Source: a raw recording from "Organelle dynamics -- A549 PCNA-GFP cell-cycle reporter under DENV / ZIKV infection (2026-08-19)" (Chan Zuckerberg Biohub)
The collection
Live A549 human lung adenocarcinoma cells, endogenously tagged with PCNA-GFP, were left uninfected (well B2) or infected with dengue (B3) or Zika virus (B4) at MOI 5, with 25 fields per condition and 70,000 cells seeded per well. They were imaged in 3D on the mantis label-free and light-sheet microscope to follow a cell-cycle reporter during infection. This field was not chosen for what it shows and may be uneventful.
This movie: one Zika field, well B4. Left: PCNA-GFP fluorescence (white), a reporter of DNA replication foci in S phase. Right: label-free phase of the same field, one plane. No channel reports which cells are infected. 67 frames, 30 min apart, 5 to 38 h after infection; 0.227 µm per pixel. The fluorescence is a projection that may not span the cells' whole depth, shown at gamma 0.55 with fixed contrast; the brightest parts can saturate. Bleaching, drift and focus are not corrected. Fields of one well can overlap, so they are not independent replicates.

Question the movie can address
Do the PCNA signal and the appearance and behaviour of the cells change between 5 and 38 h after Zika infection, and if so how and when, compared with uninfected and dengue wells?

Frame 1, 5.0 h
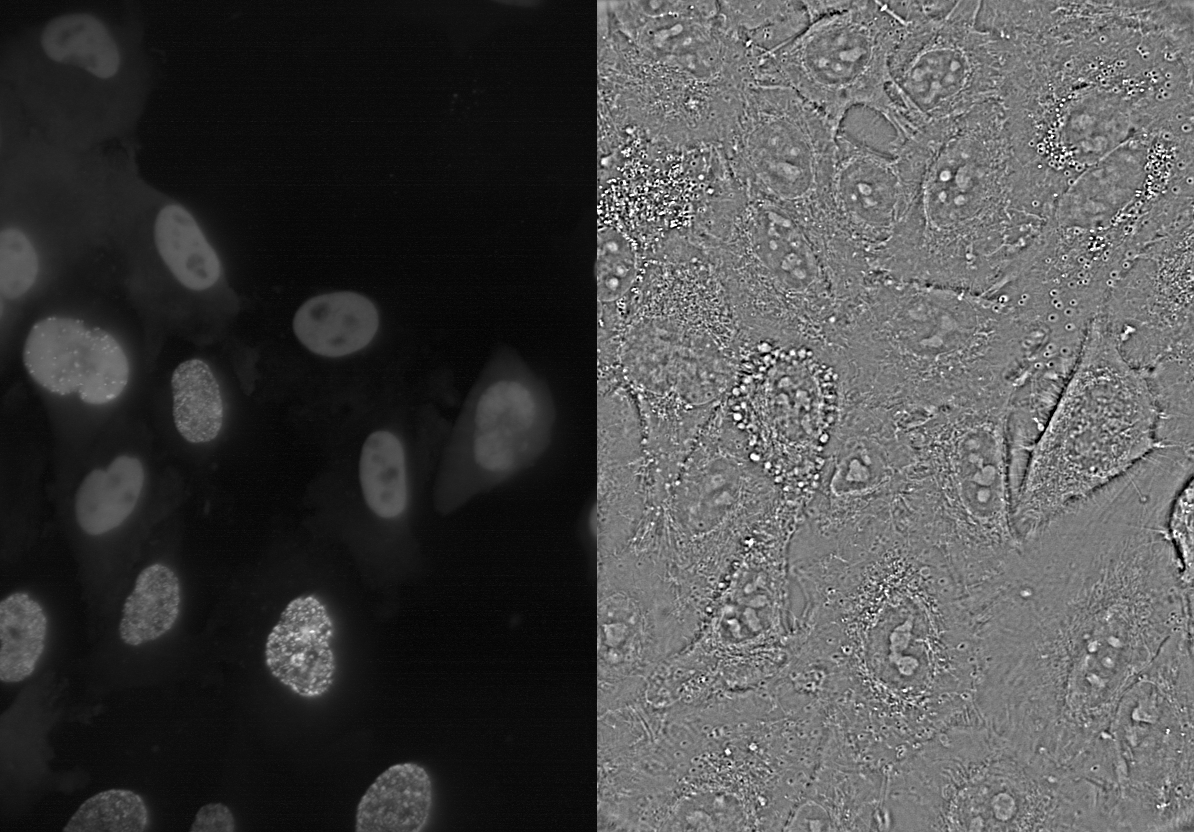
These are A549 lung epithelial cells in a nearly confluent sheet, each with its own cell-cycle clock. PCNA is the ring-shaped clamp that holds DNA polymerases on their template. It is spread through the nucleoplasm in G1 and G2 and gathers into replication foci in S phase, so the tagged protein shows both whether and how far a cell has copied its genome.

Zika, by contrast, copies its RNA in the cytoplasm on remodelled ER. The experiment asks whether that disturbs the host cycle, cell structure or survival. At 5 h, early in infection, I would expect little visible damage.

The culture is unsynchronized: roughly half of the visible PCNA-GFP nuclei are replicating. Fine, dense foci suggest early S; sparse puncta, many along the rim of one large nucleus, suggest late S. Other nuclei are smooth, with PCNA excluded from nucleoli, in G1 or G2. One angular cell also holds PCNA in its cytoplasm; its cycle stage is unclear.

Several cells with intact nuclei in phase show almost no PCNA-GFP; perhaps they are untagged, quiescent or poorly illuminated. Most cells are flat and spread, and a few carry refractile perinuclear droplets or vesicles, probably lipid or endolysosomal. These cannot be attributed to Zika without the uninfected wells.

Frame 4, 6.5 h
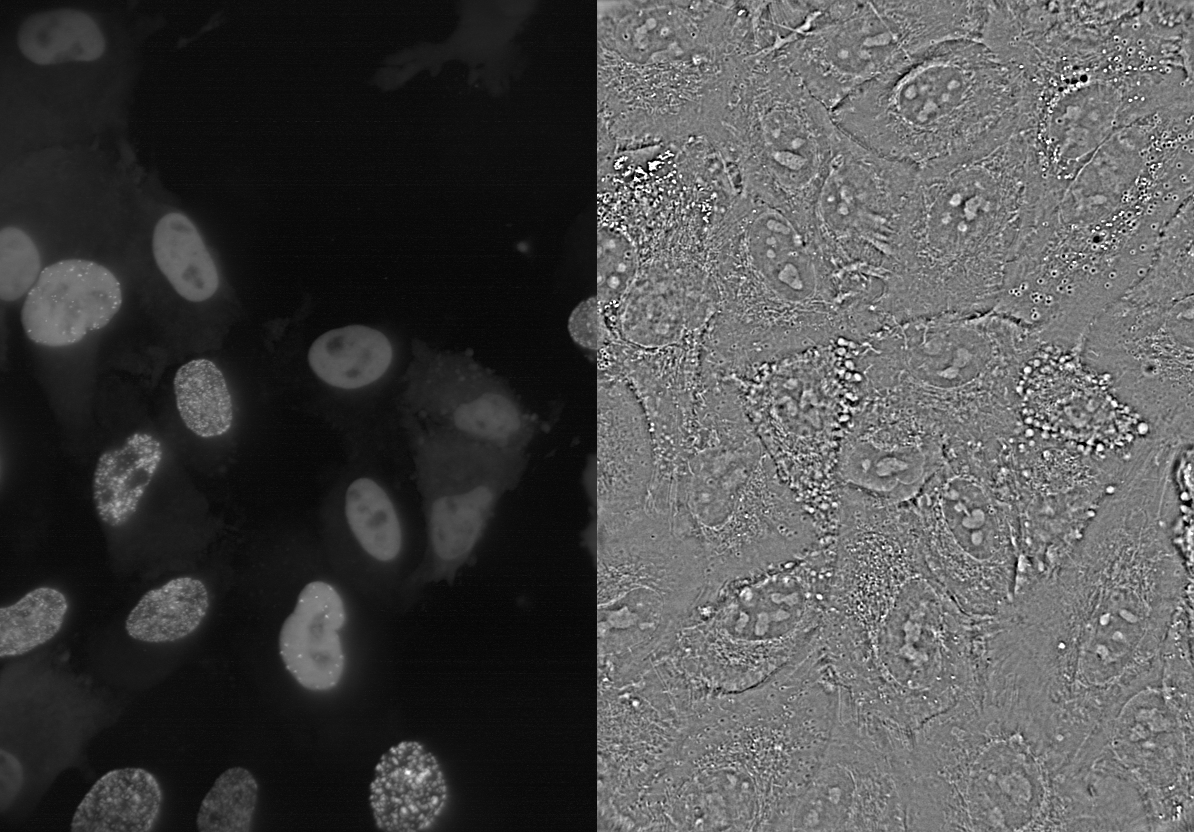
The cell cycle is still running at several points: within 90 minutes, different cells enter S phase, finish it and divide. The angular cell was probably in late prophase or early prometaphase at 5 h: it lacked nucleoli, and PCNA was already leaking into its cytoplasm although the nucleus was still the brighter compartment. By 5.5 h it had rounded and was pinching in two; its daughters then flattened and showed nuclear PCNA again by 6 to 6.5 h, dim so far, probably as their envelopes re-formed and import resumed.

One smooth nucleus gathered PCNA into many foci between 5.5 and 6 h, so it had been in G1 and has probably fired its first origins. Another nucleus's foci coarsened until 6 h, then most dissolved within 30 minutes, leaving a few puncta in a smooth nucleoplasm. Its clamps have probably been unloaded as the last heterochromatin finished copying. The large nucleus holds that sparse pattern throughout, consistent with very late S or early G2.

No arrest or death is evident, though these cells' infection status is unknown.

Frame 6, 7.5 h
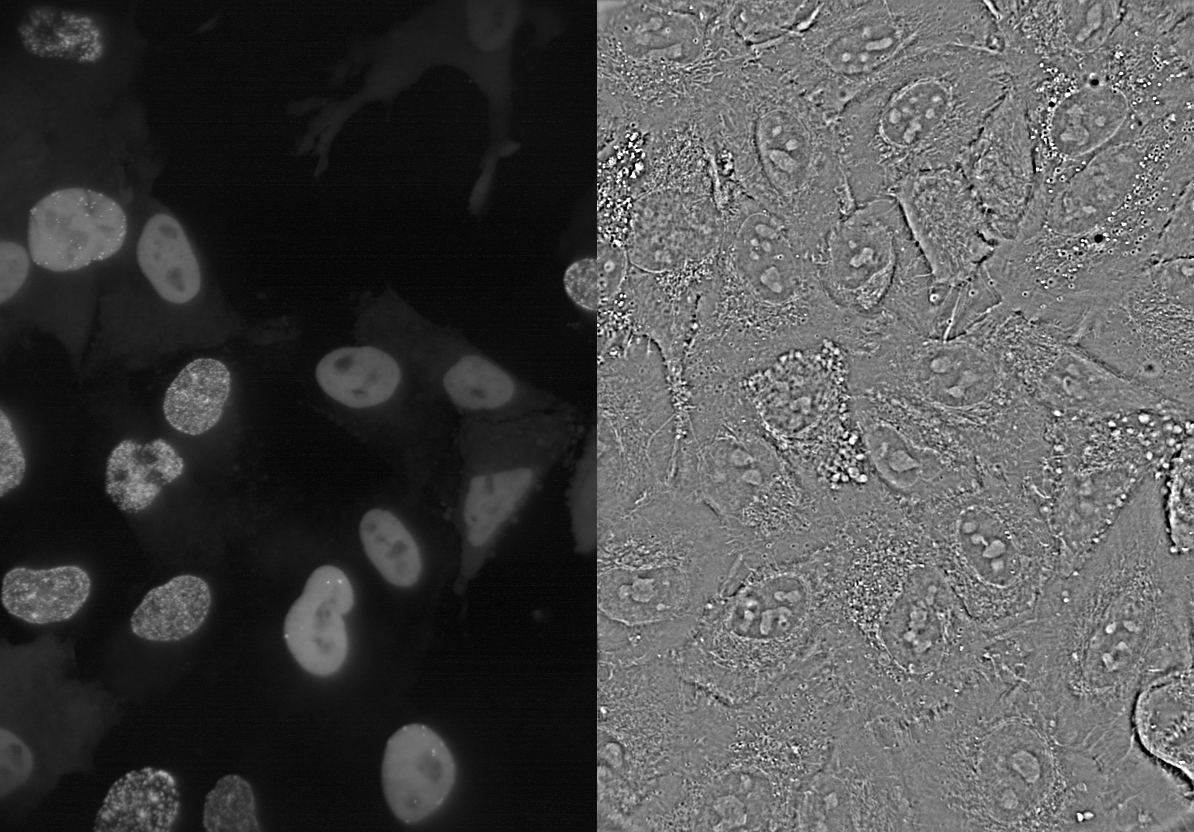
The cells keep cycling, and S phase again starts and ends abruptly. A smooth nucleus at the sheet's edge gathered PCNA into dense patches between 7 and 7.5 h, probably as early origins fired. In another, coarse foci persisted through 7 h, then nearly all dissolved in 30 minutes, leaving a larger, smooth nucleus with a few rim puncta. Two earlier nuclei still hold such puncta, so the last clamps linger after bulk replication ends, perhaps at slow heterochromatin.

The recent daughters have flattened, losing their refractile surface beads, and their nuclei now hold more PCNA with clearer nucleolar gaps, consistent with continued import into G1 nuclei.

A cell with almost no PCNA-GFP lost its distinct nucleoli by 7 h; two angular cells without clear nuclei lie there at 7.5 h, so it probably divided. If so, not all dim cells are quiescent. Another dim cell has rounded at the margin, either entering mitosis or detaching. No infection effect is identifiable yet.

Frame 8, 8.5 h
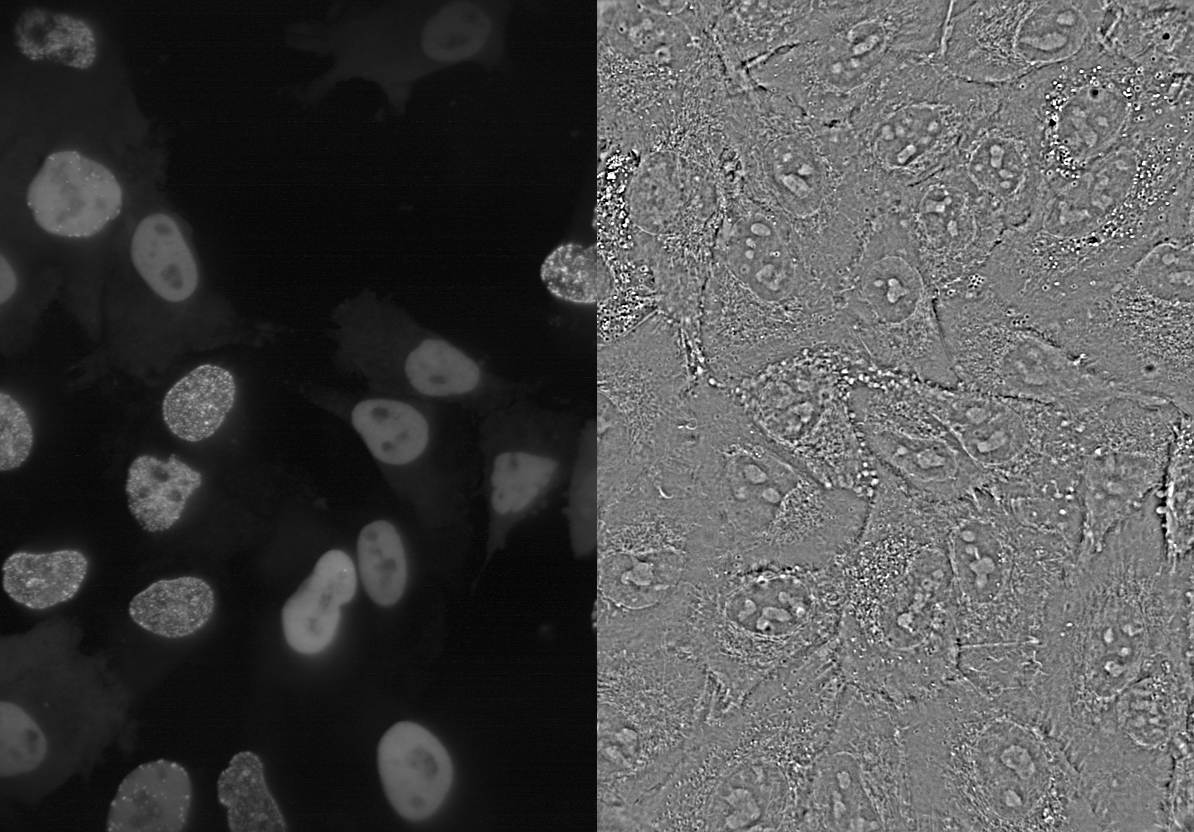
The cells are now completing S phase in steps. One nucleus at the sheet's edge kept coarse foci through 8 h, then lost most of them by 8.5 h, leaving a smooth nucleoplasm with small rim puncta. This is the third such collapse, so unloading after bulk replication looks like a reproducible switch. The bilobed nucleus and a large oval one have now lost their last puncta too, so both are probably in G2. The largest nucleus still holds its puncta, so this final stage varies in length.

Elsewhere, the recently activated nucleus's dense patches are spreading into finer, more even foci, probably as more early origins fire, while another nucleus's foci are coarsening toward later S.

The two angular dim cells have re-formed compact nuclei with nucleoli, strengthening the case for division. The rounded dim cell was replaced by a flattened cell with a small nucleus, so mitotic exit is likelier than detachment. Nothing here suggests a Zika-induced block.

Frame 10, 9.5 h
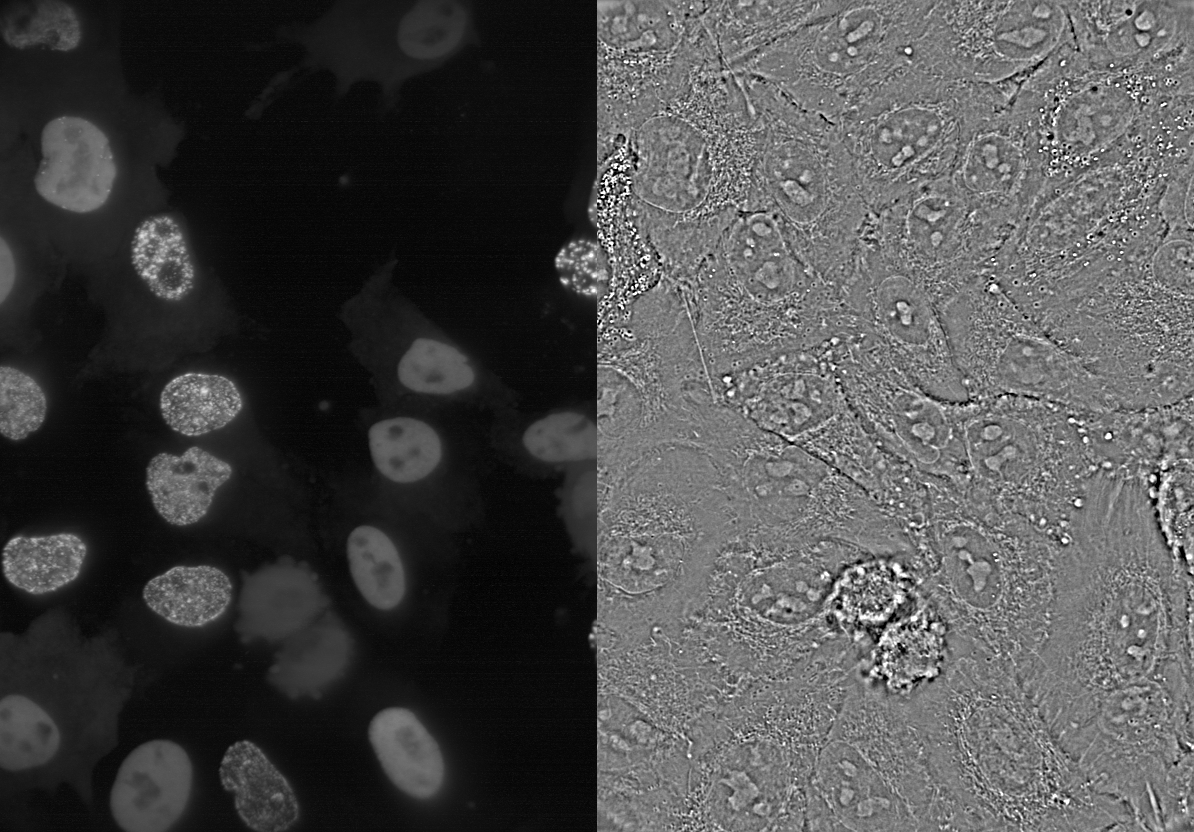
The bilobed nucleus's cell has gone from G2 to two daughters within an hour, so at least this cell passed both the S-phase exit and mitotic entry controls. At 9 h PCNA filled the still angular cell evenly, with no nuclear outline in phase, so the envelope had broken down and the nuclear pool had diluted into the cytoplasm before rounding. By 9.5 h two blebbing, refractile daughters sit side by side, PCNA still throughout them.

Breakdown came about 2.5 h after this cell's bulk foci dissolved, yet clear puncta were still present at 8 h, at most an hour before it. Some lingering clamps may therefore persist into G2, making bulk focus collapse the better marker of S-phase exit.

A smooth nucleus in the upper part of the sheet formed faint foci by 9 h and bright clusters by 9.5 h, probably as early origins fired. The large nucleus at the lower edge lost its rim puncta by 9 h, consistent with G2, whereas the largest nucleus retains a few.

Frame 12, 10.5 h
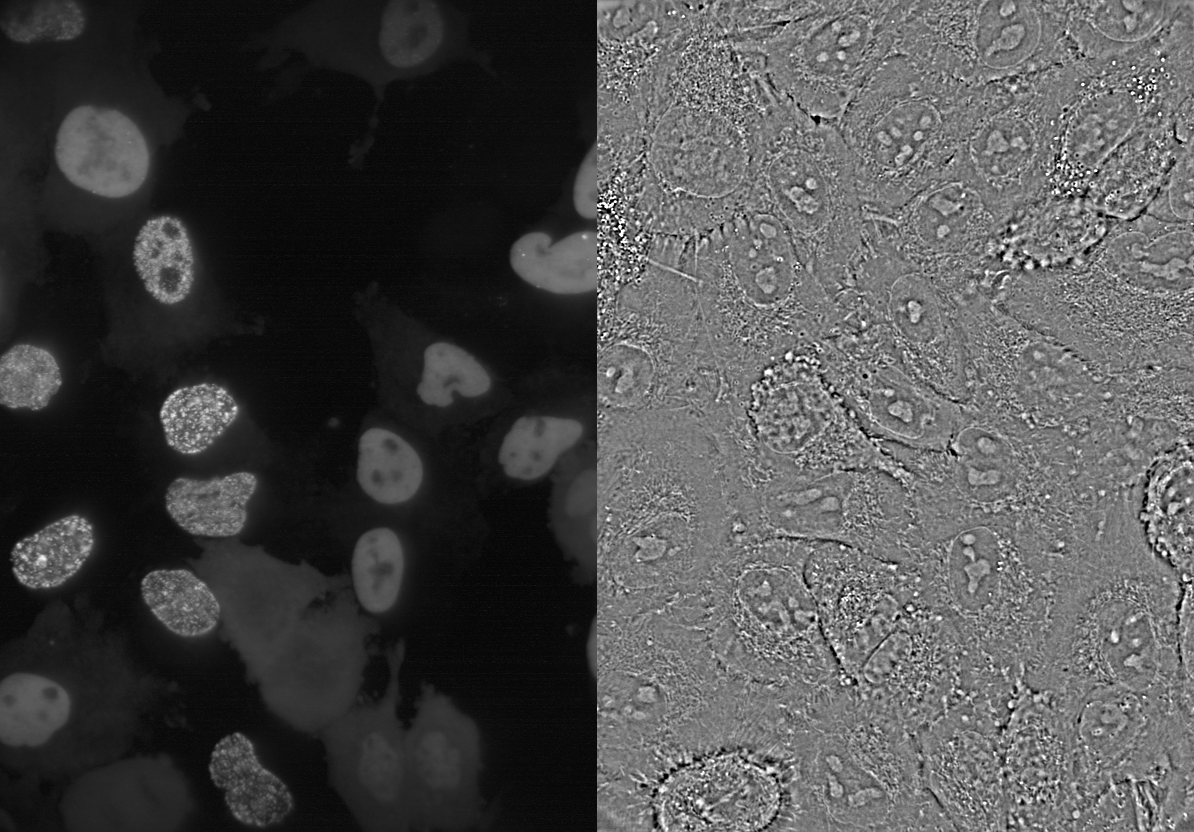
Several cells passed from G2 into mitosis this hour, so the G2/M control still permits division. A smooth nucleus low in the sheet was intact at 9.5 h. By 10 h its cell had rounded with PCNA dispersed throughout, and by 10.5 h two spread daughters held faint nuclear PCNA. The large nucleus at the lower edge, puncta-free since 9 h, has now lost its envelope as its cell rounds. An almost PCNA-negative cell at the upper right probably divided too.

Daughters appear to recover unevenly. The earlier pair has flattened and re-formed compact nuclei in phase, yet PCNA remains mostly cytoplasmic; perhaps import is slower there, or the overlying cytoplasm masks it.

One nucleus at the right margin held large, bright foci until 10 h, then only a few puncta in a smooth nucleoplasm: a fourth abrupt S-phase exit. The largest nucleus has finally lost its puncta, consistent with G2. Elsewhere the upper nucleus's clusters have become finer and more even, as expected when more origins fire.

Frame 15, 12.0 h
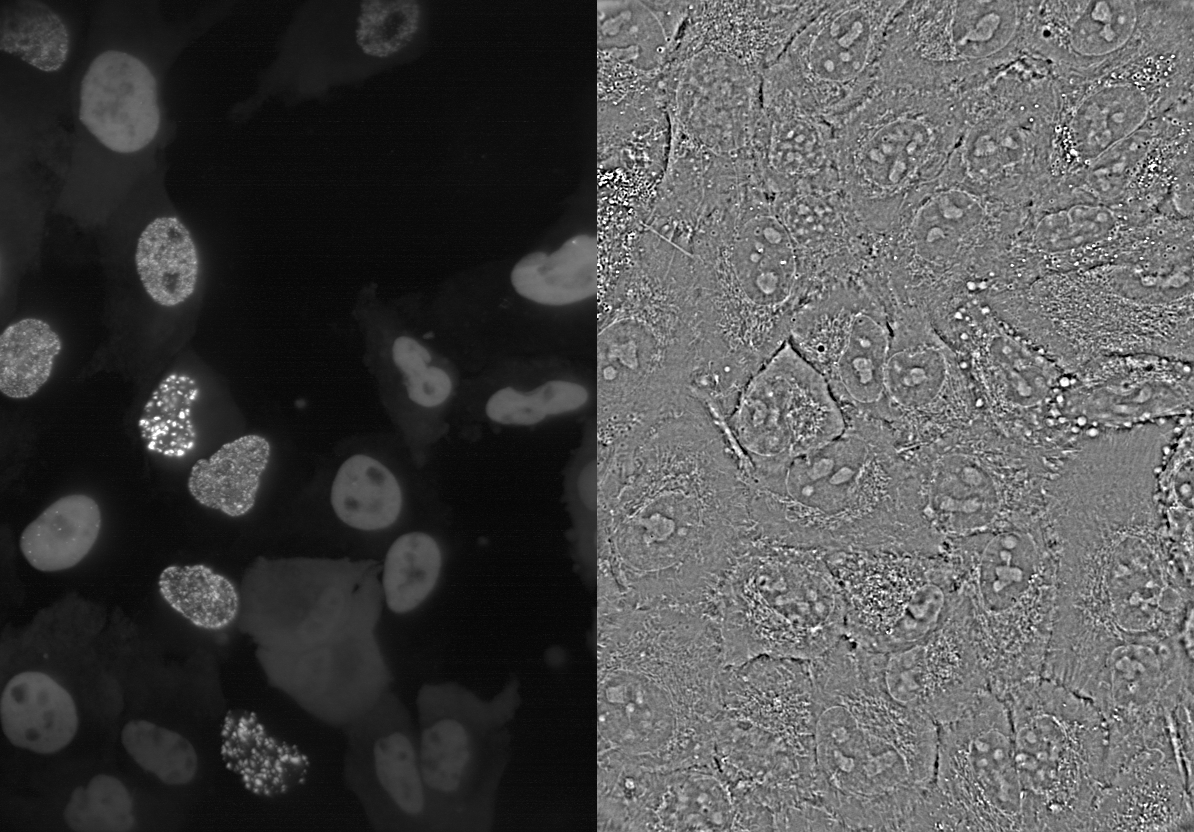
S phase keeps running to completion. In the nucleus at the left of the sheet, PCNA foci coarsened until 11.5 h, then almost all dissolved by 12 h: a fifth abrupt exit. Two others, including the newly prominent bilobed nucleus low in the sheet, are concentrating PCNA into fewer, brighter foci, probably as late heterochromatin replicates. At the top, a nearly smooth nucleus has gained foci since 11 h, probably entering S.

Mitosis also continues. The rounded cell at the lower edge divided by 11 h, and its daughters now hold clear nuclear PCNA. Near the upper left, a PCNA-dim cell lost its nucleus, produced two refractile daughters by 11.5 h, then flattened with small nucleoli by 12 h.

Against these quick recoveries, the pair born around 9.5 h lags, with PCNA still mostly cytoplasmic 2.5 h later and one nucleus only faintly outlined. Nuclear import may be slow, or thick cytoplasm may hide the nuclei. Uninfected daughters in another well can be comparably slow, so the lag need not reflect infection.

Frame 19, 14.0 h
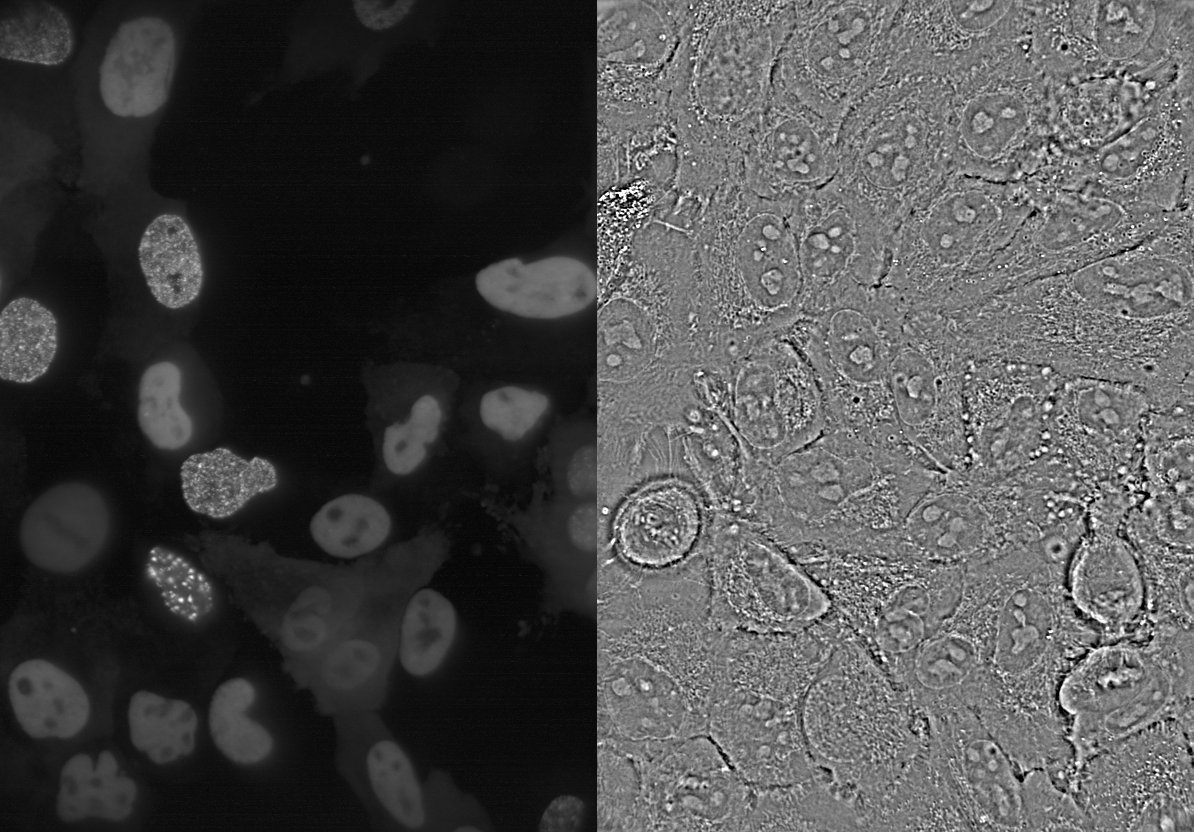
S-phase exit is still abrupt: the two nuclei with coarse foci at 12 h lost nearly all of them by 12.5 h, and their last puncta faded over the next 1 to 1.5 h. A third nucleus gathers fine foci into fewer, brighter ones through 14 h, approaching late S.

Mitotic entry also continues. A smooth nucleus at the left was intact at 13.5 h, two hours after its last coarse foci; by 14 h its cell is round, and a PCNA-poor band across it probably marks chromosomes aligned at metaphase. PCNA-dim cells divide too: one at the upper right and one at the lower right have produced paired refractile daughters by 14 h.

The lagging pair slowly regains nuclear PCNA, so import was delayed rather than abolished. A border between the two daughters was visible until about 12 h, so they are probably separate cells pressed together.

Several interphase nuclei become more indented or lobed, including one still replicating. Uninfected nuclei at this age are nearly all smooth ovals. In other work Zika's replication vesicles gather on one side of the A549 nucleus inside a microtubule cage (PMC13288479), which could deform it, but crowding or migration could do this too.

